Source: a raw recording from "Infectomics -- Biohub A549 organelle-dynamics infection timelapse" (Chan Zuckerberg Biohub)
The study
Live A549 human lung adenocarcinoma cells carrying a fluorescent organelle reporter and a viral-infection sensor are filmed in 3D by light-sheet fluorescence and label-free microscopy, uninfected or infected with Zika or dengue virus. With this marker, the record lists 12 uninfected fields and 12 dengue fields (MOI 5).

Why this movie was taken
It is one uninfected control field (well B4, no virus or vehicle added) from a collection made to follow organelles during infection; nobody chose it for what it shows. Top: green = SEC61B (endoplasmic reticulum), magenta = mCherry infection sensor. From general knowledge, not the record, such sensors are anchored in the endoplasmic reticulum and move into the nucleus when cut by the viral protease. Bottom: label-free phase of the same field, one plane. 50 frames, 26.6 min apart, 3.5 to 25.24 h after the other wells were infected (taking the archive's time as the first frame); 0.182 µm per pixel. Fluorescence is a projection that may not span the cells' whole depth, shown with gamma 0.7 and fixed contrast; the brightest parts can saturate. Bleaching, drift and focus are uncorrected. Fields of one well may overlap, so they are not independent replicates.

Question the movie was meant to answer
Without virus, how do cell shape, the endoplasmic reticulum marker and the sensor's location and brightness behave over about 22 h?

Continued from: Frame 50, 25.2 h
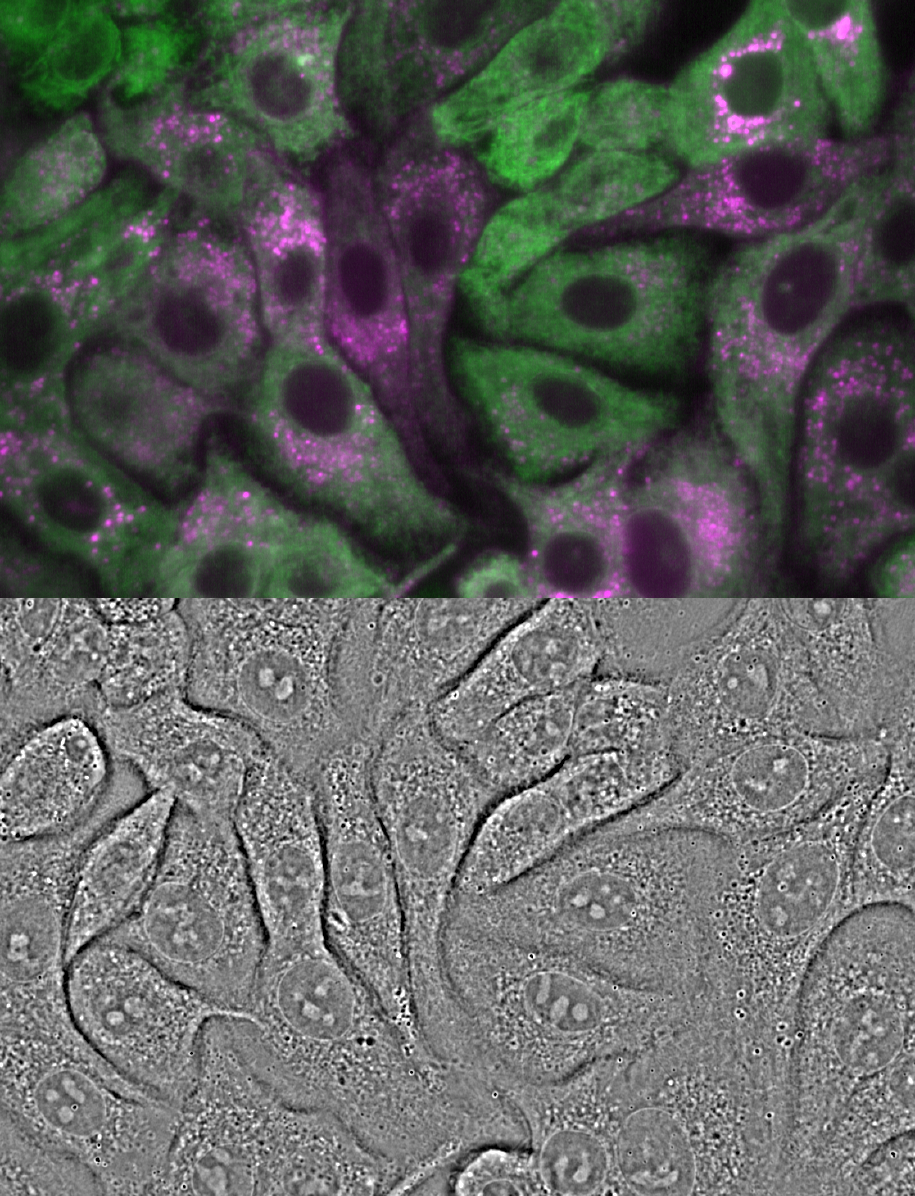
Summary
These uninfected A549 cells kept migrating, dividing and re-spreading as their layer tightened. SEC61B-marked ER filled the cytoplasm and followed cell shape: it entered the central cell's new fan at 4.4 h and the migrating cells' fronts and tails. mCherry puncta, probably lysosomes, where mCherry resists degradation (PMC3931630), mostly stayed near nuclei, packing when cells narrowed and dispersing when they flattened.

Seven divisions were seen, two of them very probable rather than certain: a flat cell at left (two daughters by 6.6 h), the large central cell (round at 12.8 h, two cells at 13.3 h), a SEC61B-bright cell (14.1–14.6 h), the arm-bearing lower cell (20.8–21.2 h, very probable), the triangular SEC61B-bright cell (21.7–22.1 h), an upper-left corner cell (22.1–22.6 h, very probable) and its neighbour (23.9–24.4 h). A cell at the lower border also rounded at 19.5–19.9 h, mostly out of view. Rounding probably reflects actomyosin tension and reduced adhesion; the central cell's ball was about 18 µm wide. The central daughters regained broad nuclei by 13.7 h and flattened by 14.1 h, whereas daughters among bright neighbours spread more slowly. By 25.2 h most of the open gaps had closed, through both division and spreading.

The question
The movie answers it for one field. Shape varied greatly without virus: cells rounded, divided, withdrew processes and re-spread, and spindle cells moved about 11 µm/h. SEC61B stayed cytoplasmic, with strong cell-to-cell differences. Its bright end dimmed by about 45% over the movie, as it did in two other uninfected fields, including one without sensor, so bleaching or another plate-wide cause is likelier than ER loss. The brightest puncta also faded.

Sensor stayed largely outside nuclei. Among seven followed nuclei, mCherry held or fell in five. It rose in two, most in the large nucleus near the lower edge, which peaked near 13 h at about 1.6 times its starting level and returned close to it by 25.2 h. It still looks hazier at the end because SEC61B over it faded. Even there, nuclear mCherry stayed below about 0.7 of the surrounding cytoplasm. In one dengue field of the same plate, the median nucleus was about five times brighter than here by 12 h and about twice as bright as its cytoplasm. A related ER-anchored reporter likewise entered nuclei from about 8 h of dengue infection but not in mock cells (PMC9640912). Faint, passing nuclear haze is therefore baseline, while sustained filling is not, although one field of each kind cannot set an exact threshold.

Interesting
1. Sister cells inherited puncta unevenly in the first division, about four- to eightfold by signal, but within about twofold in the second. Organelle position at mitotic entry might set later sensor load. I am fairly sure of the difference, not its cause. Lysosome dye, full-depth imaging and many tracked divisions would test it.

2. Refractile granules beside the large right-hand nucleus stay abundant to about 16 h, shifting from its side into a cap, then thin out by 19.0 h; fewer remain at 25.2 h. Lipid-droplet use, lamellar-body secretion or dispersal could explain this; so could focus, since phase is one plane. I am moderately sure of the change. Neutral-lipid and lamellar-body markers, phase stacks and lipolysis inhibition would distinguish them.

3. The large lower nucleus carried a passing mCherry haze without virus. Cytoplasm sampled above or below it, or a little free mCherry, could explain this; mCherry has been reported to reach nuclei through autophagy and lysosomes in uninfected HeLa cells (PMC13399571). I am sure of the haze, not its source. Full-depth stacks, an uncleavable sensor and blocking lysosomal fusion would test it.

